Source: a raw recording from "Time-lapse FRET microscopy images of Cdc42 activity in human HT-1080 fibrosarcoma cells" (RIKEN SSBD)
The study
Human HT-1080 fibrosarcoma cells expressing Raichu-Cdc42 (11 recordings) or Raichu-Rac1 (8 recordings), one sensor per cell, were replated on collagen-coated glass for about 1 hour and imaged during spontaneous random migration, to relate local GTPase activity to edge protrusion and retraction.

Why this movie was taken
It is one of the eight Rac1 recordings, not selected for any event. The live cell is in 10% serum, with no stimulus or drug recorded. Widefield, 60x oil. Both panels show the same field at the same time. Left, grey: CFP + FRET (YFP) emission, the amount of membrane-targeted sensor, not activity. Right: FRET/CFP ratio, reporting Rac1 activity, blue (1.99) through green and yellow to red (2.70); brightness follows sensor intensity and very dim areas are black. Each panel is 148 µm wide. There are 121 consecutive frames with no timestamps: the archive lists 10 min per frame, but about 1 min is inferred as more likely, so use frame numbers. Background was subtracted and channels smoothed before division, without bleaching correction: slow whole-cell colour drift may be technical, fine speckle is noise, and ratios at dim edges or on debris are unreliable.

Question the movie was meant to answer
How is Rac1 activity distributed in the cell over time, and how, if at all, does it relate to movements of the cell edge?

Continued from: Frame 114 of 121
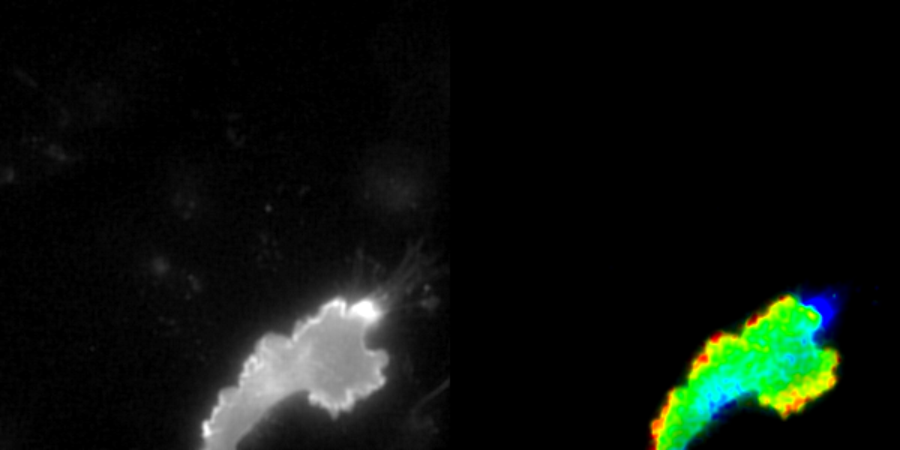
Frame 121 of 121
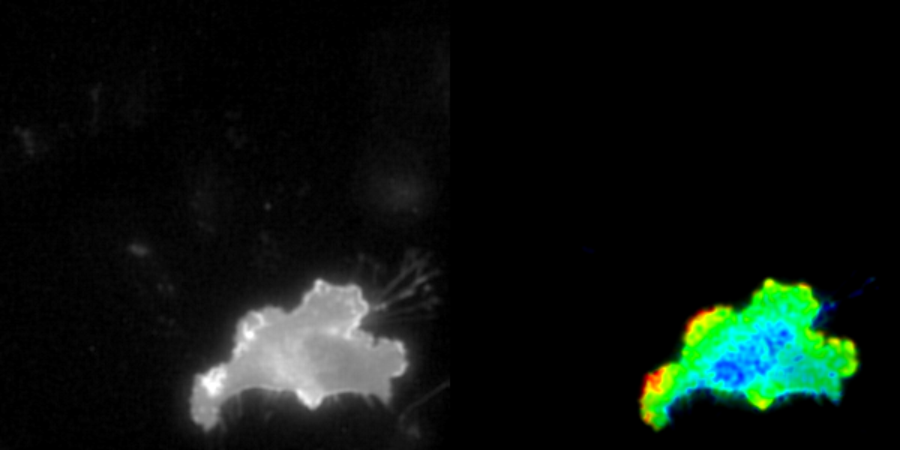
The cell draws its body up between the remaining fronts, pulling in the arm that had run out of view: its end enters the field by frame 118. The low-ratio, sensor-bright body fills the centre, while the concave rear flattens into a taut margin with fine fibres.

The neck-derived lobe stays broadly Rac1-high through frame 117, although its lower side is already fraying into spikes. From frame 118 its activity falls, and that side withdraws by roughly 5–8 µm, although its outer end still advances. Myosin tension along the rear probably wins there. The sensor-bright knob sinks inward and is nearly gone by frame 120, supporting membrane reabsorption, while the lobe beside it widens and advances by up to about 5 µm.

The opposite rim stays Rac1-high but splits into two lobes by frame 121, so drift alone cannot explain the losses.

Across the recording, high Rac1 usually marks advancing rims, and lobes about to collapse usually lose activity over several frames beforehand. Active tips can stay anchored without advancing, and most lose their activity just before letting go. Local activity therefore seems to favour protrusion, with adhesion and tension helping decide the outcome; these correlations cannot prove cause.

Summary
Active Rac1 is thought to drive branched actin assembly at the edge, while adhesions hold the membrane and myosin pulls it back. This cell turns by building rival lamellae and discarding losers. It starts as a crescent with Rac1 activity rising toward its convex rim (frame 1). It then splits into two fronts (frames 14–22), loses the upper one (frames 26–34) and releases its tail (frames 41–42). It re-forms a crescent by frame 45, sheds another tail by frame 52 and crawls with front and rear coupled (frames 54–60).

The upper lobe collapses by frame 64. By frame 81 the old front has become a concave, low-ratio rear, and a surviving Rac1-high corner leads the near-reversal, partly out of view. That corner becomes a dome (frames 85–94), which frays and retracts as its neck sprouts a new front (frames 104–114). At frame 121 several lobes still compete. Retraction is often abrupt, within one frame, and leaves fibres, consistent with stored tension released as adhesions break.

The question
Largely answered as a correlation, not as a cause. Rac1 activity is lowest over the cell body and concave rear and highest in a band at advancing rims, although thickness and internal membrane may lower the central ratio. Advancing edges average a ratio near 2.49 and withdrawing edges 2.17. Across the recording the ratio tracks edge velocity (r about 0.7 for the movement just made, 0.6 for the next), so overall it accompanies movement rather than clearly leading it. Part of this arises because collapse brings low-ratio body membrane to the edge. In A431 cells Rac activity likewise follows edge velocity with minimal delay (PMC10724141).

Edges at rest avoid most of that bias: those about to collapse average 2.24, those that stay 2.34 and those about to advance 2.41. Three other Rac1 cells show the same order. In most collapses activity drains over three to six frames while the rest of the rim holds (frames 22–25, 28–33, 39–42, 61–63), and its rise precedes protrusion at the neck (frames 104–107). The relation is not strict: Rac1-high tips stay anchored without advancing, one tail let go with its tip still active (frames 66–67), and the dome advances as its activity declines (frames 99–104). Earlier tension could lower Rac1 and break adhesions alike; no perturbation separates them, and timing and dim edges remain uncertain.

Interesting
1. Tail release and Rac1. The Rac1-high area nearly doubles after one release (frames 52–56), perhaps because falling tension favours protrusion; in neutrophils membrane tension limits actin assembly (PMC4900667). Confidence is low: no broad burst follows the frame 64 collapse, and the rises at frames 80–82 and 104–106 precede the arm releases. Laser-cutting tails while imaging Rac1 and a membrane-tension probe would test it.

2. Activity on trapped tips. Thinning tails keep Rac1-high tips without advancing (frames 37, 66, 97), and most lose the activity in the last few frames before release. Narrow necks might isolate active Rac1 or limit actin supply. Confidence is moderate that the pattern recurs, low on mechanism, since dim edges can distort ratios. An inactive-sensor control, photobleaching across the neck and actin imaging would help.

3. Membrane gathered at retracted arms. Sensor-bright spots without ratio peaks appear after release. Two fade within about seven frames (frames 52–58, 114–120), but one stays bright for ten until it leaves view (frames 83–93). They may be folded membrane that is reabsorbed at different rates, perhaps supplying new protrusions. Confidence is moderate for gathering, low for reuse. An inert membrane marker, photoconversion and blocked endocytosis could separate unfolding from uptake.

